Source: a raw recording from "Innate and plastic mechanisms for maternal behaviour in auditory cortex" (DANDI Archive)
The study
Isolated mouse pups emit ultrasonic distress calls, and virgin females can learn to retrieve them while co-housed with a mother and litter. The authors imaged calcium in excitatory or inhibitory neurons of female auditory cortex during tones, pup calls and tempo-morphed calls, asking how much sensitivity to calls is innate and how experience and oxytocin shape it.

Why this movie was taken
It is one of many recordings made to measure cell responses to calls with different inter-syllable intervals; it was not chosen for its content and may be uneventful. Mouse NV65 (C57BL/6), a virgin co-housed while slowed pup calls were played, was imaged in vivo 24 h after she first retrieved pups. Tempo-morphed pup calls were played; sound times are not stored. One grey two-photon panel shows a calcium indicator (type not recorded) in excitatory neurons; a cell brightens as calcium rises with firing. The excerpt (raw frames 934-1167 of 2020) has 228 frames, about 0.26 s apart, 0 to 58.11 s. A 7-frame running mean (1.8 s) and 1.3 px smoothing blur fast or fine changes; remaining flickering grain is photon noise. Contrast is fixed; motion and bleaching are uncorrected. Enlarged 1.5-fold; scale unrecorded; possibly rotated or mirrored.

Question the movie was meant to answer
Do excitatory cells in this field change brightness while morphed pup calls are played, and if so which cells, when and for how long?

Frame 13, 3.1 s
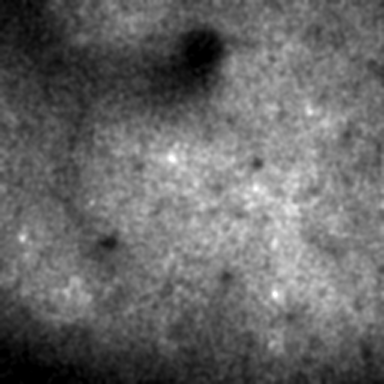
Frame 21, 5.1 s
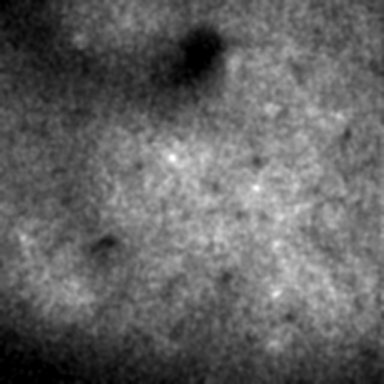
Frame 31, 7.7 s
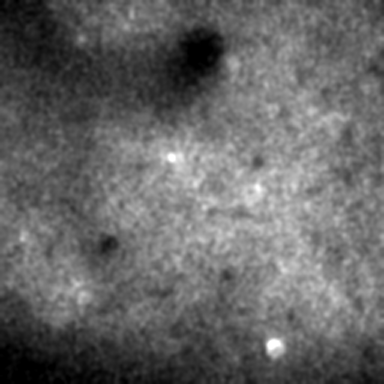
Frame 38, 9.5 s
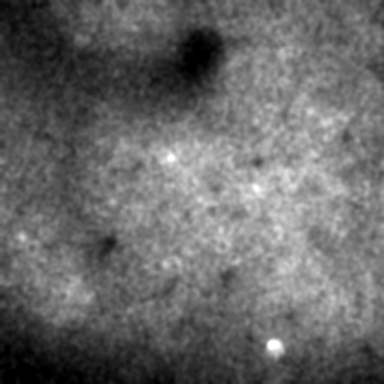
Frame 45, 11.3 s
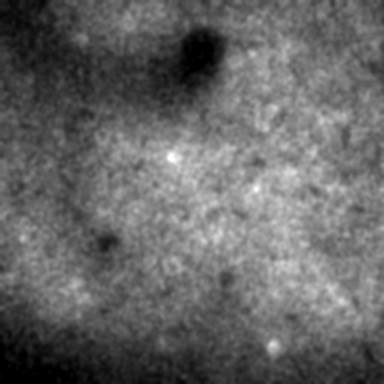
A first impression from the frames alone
The shared neuropil rises may follow a clock of about 6.4 s with missed or weak beats. Measured in the notes: neuropil peaks fall near 3.6, 10 and 16.4 s, a weaker rise starts near 23 s, and small rises occur near 42 and 47.8 s. These lie close to one series spaced about 6.4 s (3.6, 10.0, 16.4, 22.8, 29.2, 35.6, 42.0, 48.4 s). No comparable rise appears near 29 s, and the 37.6 s peak is about 2 s late and coincides with movement. The summary treats the rhythm as broken after three beats, but the later small rises could put it back in phase. Inference: regular sound trials with variable or adapting responses would give this, and so would slow brain-state fluctuation. With few peaks and a fitted period, chance is a real alternative.

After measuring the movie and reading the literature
Brain background flickers irregularly, without a 6.4-second clock
The background glow of this mouse's auditory cortex does rise and fall every few seconds, but only five of nine rises fit the proposed 6.4-second clock, a fit that a freely chosen period can reach by chance, and no other recording opened supports that clock.

While tempo-morphed pup calls were played, the diffuse neuropil glow in this virgin mouse's auditory cortex rose and fell by several percent. Those rises are real: nine peaks of at least 2% stand out, at 3.6, 10.8, 16.4, 20.0, 24.6, 37.6, 42.0, 47.9 and 54.8 s. Image shift is small except at 35-39 s.

The first reader proposed a 6.4 s clock with weak or missing beats. Five of nine peaks fall within half a second of that series and four miss by 0.8 to 2.8 s. The described 23 s rise is a trough, and a 20 s peak was overlooked. Tested at 6.4 s alone, the power is unusual (p 0.007), but the period was chosen from the peaks; with the period free, p is 0.25 and 5.5 s is stronger. Seven random peaks fit some 4-10 s period as well in 19% of draws, and after 19 s the 6.4 s component explains only 1-11% of regional variance. None of five other movies shows the clock. Aligned by raw frame number, five call movies from three mice share no 25-frame (6.4 s) phase (p 0.14), although an injected strong 25-frame response was found. That test assumes playback began at the same frame in each recording and does not bear on an intrinsic rhythm.

A side result is only suggestive. At 40 frames (10.24 s) the pooled power is the highest of any integer period (p 0.002-0.0085, scan p 0.03-0.04), with or without high-pass filtering and after dropping any movie. Recording lengths fit ten 40-frame trials per stimulus (inference), though they also divide by 25. Against it, only one of five movies is individually predicted, 43 frames has a lower pointwise p, three other periods align phases as well, one phase per mouse gives p 0.12-0.14, and cell phases scatter. I put trial locking at about one in two.

The seven-frame running mean and the 58 s excerpt, about nine possible beats, make slow humps and an accidental period easy to find; they cannot have produced the rises across the whole field by photon noise alone (inference from their size).

What is seen is irregular shared activity. What causes it was not tested: there are no sound times and no behavioural signals, and the source paper could not be opened. Twitches and arousal are known to modulate auditory cortex (PMC13326863) and are a plausible but inferred source. The clock is most likely a chance fit, and nothing new remains.

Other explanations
1. Real 6.4 s playback interval (exactly 25 frames, also a divisor of the frame counts) with variable responses: FOR, p 0.007 at the fixed period, 5 of 9 peaks, phase-only p 0.09-0.10 across movies. AGAINST, pooled p 0.11-0.14, 0.36 without the main movie, 0 of 5 other movies. About 7%.
2. Intrinsic 6.4 s rhythm (brain state or vasomotion): no shared phase would be expected, so the phase test does not exclude it. AGAINST, no stable period in this movie and a different strongest period in the two other NV65 movies. About 8%.
3. Weak sound-trial locking at 10.24 s on top of ongoing activity: about 50%, compatible with the main explanation (see there for the evidence both ways).
4. Motion or focus: can account for at most part of the 35-39 s rise, where the dark vessel also brightens. Correlation of the trace with absolute shift is 0.34 and 0.18. Frame-to-frame motion is not locked at 40 frames (p 0.40) and is weak at 25 (p 0.09). Axial motion cannot be measured.
5. Processing: a 7-frame mean merges faster events and makes slow humps from noise, and a 58 s excerpt holds only nine beats of 6.4 s, so a chance period is easily fitted. It does not itself impose 25 or 40 frames; the 40-frame result is unchanged without high-pass filtering.

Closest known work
Nearest opened: PMC13326863 (passages): spontaneous and tone-triggered whisker twitches, followed by pupil dilation, modulate a subset of mouse auditory cortex neurons. Same: a known source of both ongoing and sound-linked fluctuation in two-photon auditory cortex data. Differs: no periodic neuropil, tones rather than calls.
PMC11538960 (passages): two-photon auditory cortex, each sound repeated 10 times at 5 s intervals, neuropil subtracted, responsiveness assessed by the method of Schiavo 2020. Differs: pups, different spacing.
PMC10238096 (passages): cholinergic and noradrenergic axon signals shared across cortex and tied to behavioural state. Differs: axons.
PMC6968873 (passages): correlated spontaneous activity in mouse auditory cortex. Differs: cell networks, no rhythm.
PMC8387235 (passages): co-housed virgins and call playback; passages give no trial interval for this imaging.
PMC11023696, PMC12361817 (openings only): vasomotion, the second at 0.05-0.25 Hz, a band containing both 6.4 and 10.2 s.
Nothing is left as new: the clock is unsupported, and irregular shared activity is ordinary.

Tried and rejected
Making the 10.24 s locking the main result: rejected after a check, because 43 frames does as well or better pointwise, phase-only alignment is not specific, and one phase per mouse gives p 0.12-0.14. Citing the brightest cell (peaks 9.0, 29.2, 39.7 s, phases 31-32 of 40) as evidence: rejected, since it is one of 12 cells and the 12 phases scatter (R 0.49). Active-pixel fraction: scan p 0.64. A 20-frame trial: p 0.78. Autocorrelation alone is insensitive: a 2 sd injected 6.4 s train gave -0.09 at 6.4 s in rec_15981174, so a weak ACF in one movie is not decisive. Injection control for the phase test was a single strong case (1.2 sd, every trial); a weaker or adapting response could be missed.

